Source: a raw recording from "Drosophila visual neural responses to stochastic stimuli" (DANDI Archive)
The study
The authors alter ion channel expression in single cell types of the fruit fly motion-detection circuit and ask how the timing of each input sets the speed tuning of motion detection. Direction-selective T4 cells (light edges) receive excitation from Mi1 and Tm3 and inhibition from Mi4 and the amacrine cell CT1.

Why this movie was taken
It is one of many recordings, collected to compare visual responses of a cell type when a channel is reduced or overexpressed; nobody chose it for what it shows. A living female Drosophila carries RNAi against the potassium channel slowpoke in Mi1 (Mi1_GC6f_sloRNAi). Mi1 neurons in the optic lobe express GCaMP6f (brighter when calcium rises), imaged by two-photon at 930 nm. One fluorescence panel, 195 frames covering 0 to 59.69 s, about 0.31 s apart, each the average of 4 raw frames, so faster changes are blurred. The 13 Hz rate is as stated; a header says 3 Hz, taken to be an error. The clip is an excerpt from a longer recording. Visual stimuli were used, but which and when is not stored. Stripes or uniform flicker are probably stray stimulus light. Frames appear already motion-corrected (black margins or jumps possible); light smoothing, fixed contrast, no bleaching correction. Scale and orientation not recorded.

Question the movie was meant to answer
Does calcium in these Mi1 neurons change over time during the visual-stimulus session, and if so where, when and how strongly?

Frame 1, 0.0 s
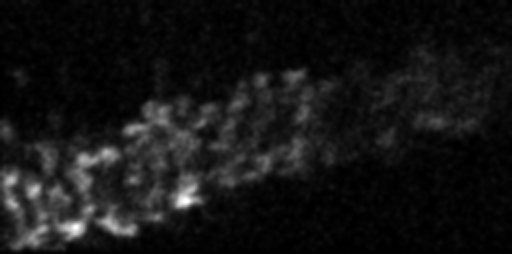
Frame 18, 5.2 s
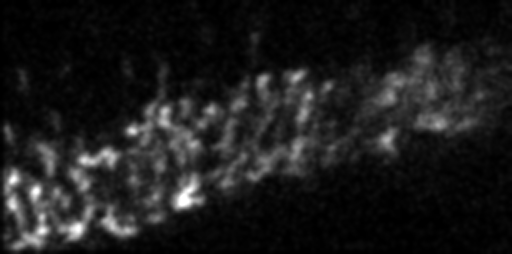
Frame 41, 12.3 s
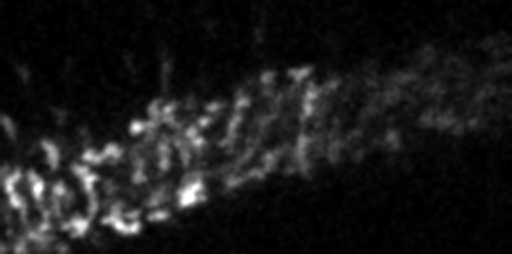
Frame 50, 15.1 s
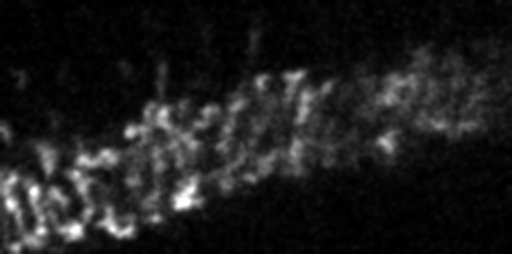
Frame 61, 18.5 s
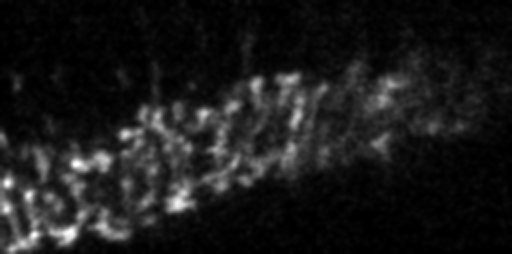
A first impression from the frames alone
Mi1 calcium makes a slow, regular 10 s excursion that the shared flicker does not explain. Seen: the dim-end arbors become high near 5, 15, 25, 35, 45 and 55 s and low between, on both margins and in the processes between. Earlier measurement: autocorrelation of about 0.7 at 10 and 20 s in the border columns; background light does not follow this rhythm, and the abrupt rises at 15.1 and 55.1 s have no counterpart in the second fly, although the brief fluctuations match. Inference: a repeating local stimulus falling on different receptive fields in the two flies is simplest. A slow circuit or whole-animal rhythm (state, retinal or body movement) is less likely but not excluded. A similar rhythm in slowpoke-overexpression flies argues against the knockdown as its cause.

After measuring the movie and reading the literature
Stimulus blocks drive the 10 s Mi1 rhythm
The slow 10-second rise and fall of calcium in these fly visual neurons follows the visual stimulus, which changes its flicker every 5 seconds; in this fly the neurons at one end are dimmer, not brighter, during strong slow flicker.

Three limits come first. I had no stimulus log and no source Methods, no receptive-field map and no plain control. One test also narrowed my first reading: the two stimulus periods differ in more than flicker strength.

Mi1 neurons at the dim end of this recording brighten and fade every 10 s (best period 10.00 s). Movement shares part of the cycle and may add to it, but the difference remains in frames matched for position. Averaging four raw frames blurs the flicker and mixes its frequencies, so it can distort the stray-light measure; it cannot create a slow change confined to one end of the tissue. The excerpt holds only six cycles, and motion correction before deposit cannot be inspected.

The first reader thought shared light did not explain the rhythm. It does. Light in empty parts of the image fluctuates strongly for 5 s and weakly for 5 s, in 12 of 12 blocks here and with the same period in all six flies. In the weak periods a fine stripe appears, clear in five flies and less clean in this one. At 13 Hz its rate, roughly 170-180 Hz, suggests a projector drawing grey, so I infer low-contrast periods alternating with saturated black-white noise. A true change of flicker rate is not excluded.

Calcium follows the alternation strongly in four of six flies and weakly in two, tested on blocks not used to pick the pixels. One fly with an offset schedule follows its own stimulus, which also argues against a shared session clock. A later paper mentions earlier work with noise switching between contrasts, probably this protocol.

What remains is the sign. Most responding neurons are brighter during strong slow flicker. Here the dim-end patch is dimmer in six of six strong blocks (0.030-0.054 above background) than in six of six weak ones (0.069-0.102), stepping up soon after the change and then decaying; four of the six rises are sharp. The second knockdown fly has a patch with the same sign, which held on later blocks; the remaining four flies gave none that held.

Suppression by strong contrast in the surround is my leading guess for the sign. The nearest paper I opened reports that Mi1 signals, including a level before the test step, are suppressed by a dynamic surround. I had taken larger flicker responses in weak blocks as support, but they occur over whole fields in four flies and reverse in the second knockdown fly, so that support is withdrawn. A stimulus varying in space, local adaptation and the knockdown remain open.

To decide, map each column's receptive field, then switch contrast in centre and surround separately, in knockdown and control flies.

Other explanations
1. Stimulus differing across space, or columns off the screen: about 20% for the sign. Opposite signs sit side by side in other2; stray light cannot show layout. 
2. Response to mean light or to very fast flicker in the weak blocks, or adaptation within the receptive field: about 20%. Stray mean changes little (0.954-1.078), but the fine stripe shows the two blocks differ in more than contrast. Most flies have the opposite sign. 
3. Tissue or focus movement as main cause: about 4%. Against: shift-matched differences keep their size in main (-0.51 against -0.60) and other2 (-0.44 against -0.41). Speaking for a contribution: regression cuts negative pixels from 45% to 35% in main and from 20% to 8% in other2. True focus change cannot be tested in one plane. 
4. Intrinsic circuit or whole-animal rhythm: about 1%. 
5. Stray light in the tissue signal: below 1%; empty area differs by 0.0004, dim patch by 0.039. 
6. slowpoke knockdown setting the sign: about 8%, not testable. Reversal in 2 of 3 knockdown and 0 of 3 overexpression flies, different planes, no plain control.

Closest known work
PMC10256145 (opened in passages) is the nearest paper that I opened. Same: Mi1 GCaMP6f; a dynamic surround (moving grating or stochastic) suppresses the response, and a level present before the luminance step is also suppressed. Different: centre and surround were separate, flies were not channel-altered, and there was no 5 s switching. Left as new: in 2 of 6 flies part of the Mi1 field lowers its mean calcium during strong slow flicker while other Mi1 neurons raise theirs, with a step and decay at release in main. 
The same paper says that Matulis et al. 2020 used full-field binary noise switching between low and high contrast, probably the protocol here; PMC7003801 (Matulis) could not be opened, so it may already contain this. 
Drews et al. 2020: not opened. PMC11450186: opened in passages, luminance gain control, distantly related.

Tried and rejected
Intrinsic rhythm. Motion as main cause. Mean stray light as driver. A plain strong-against-weak-flicker reading: narrowed after the row-scale test showed a fine stripe in the weak blocks. Raised gain in weak blocks as a mark of the suppressed columns: withdrawn, it is general in four flies and reversed in other2. Two response classes in every fly: rejected; negative pixels in other3 did not hold. 
Tests that could not be run: stimulus log, receptive-field mapping, centre and surround stimulated separately, darkness, a control genotype, focus in depth, source Methods.

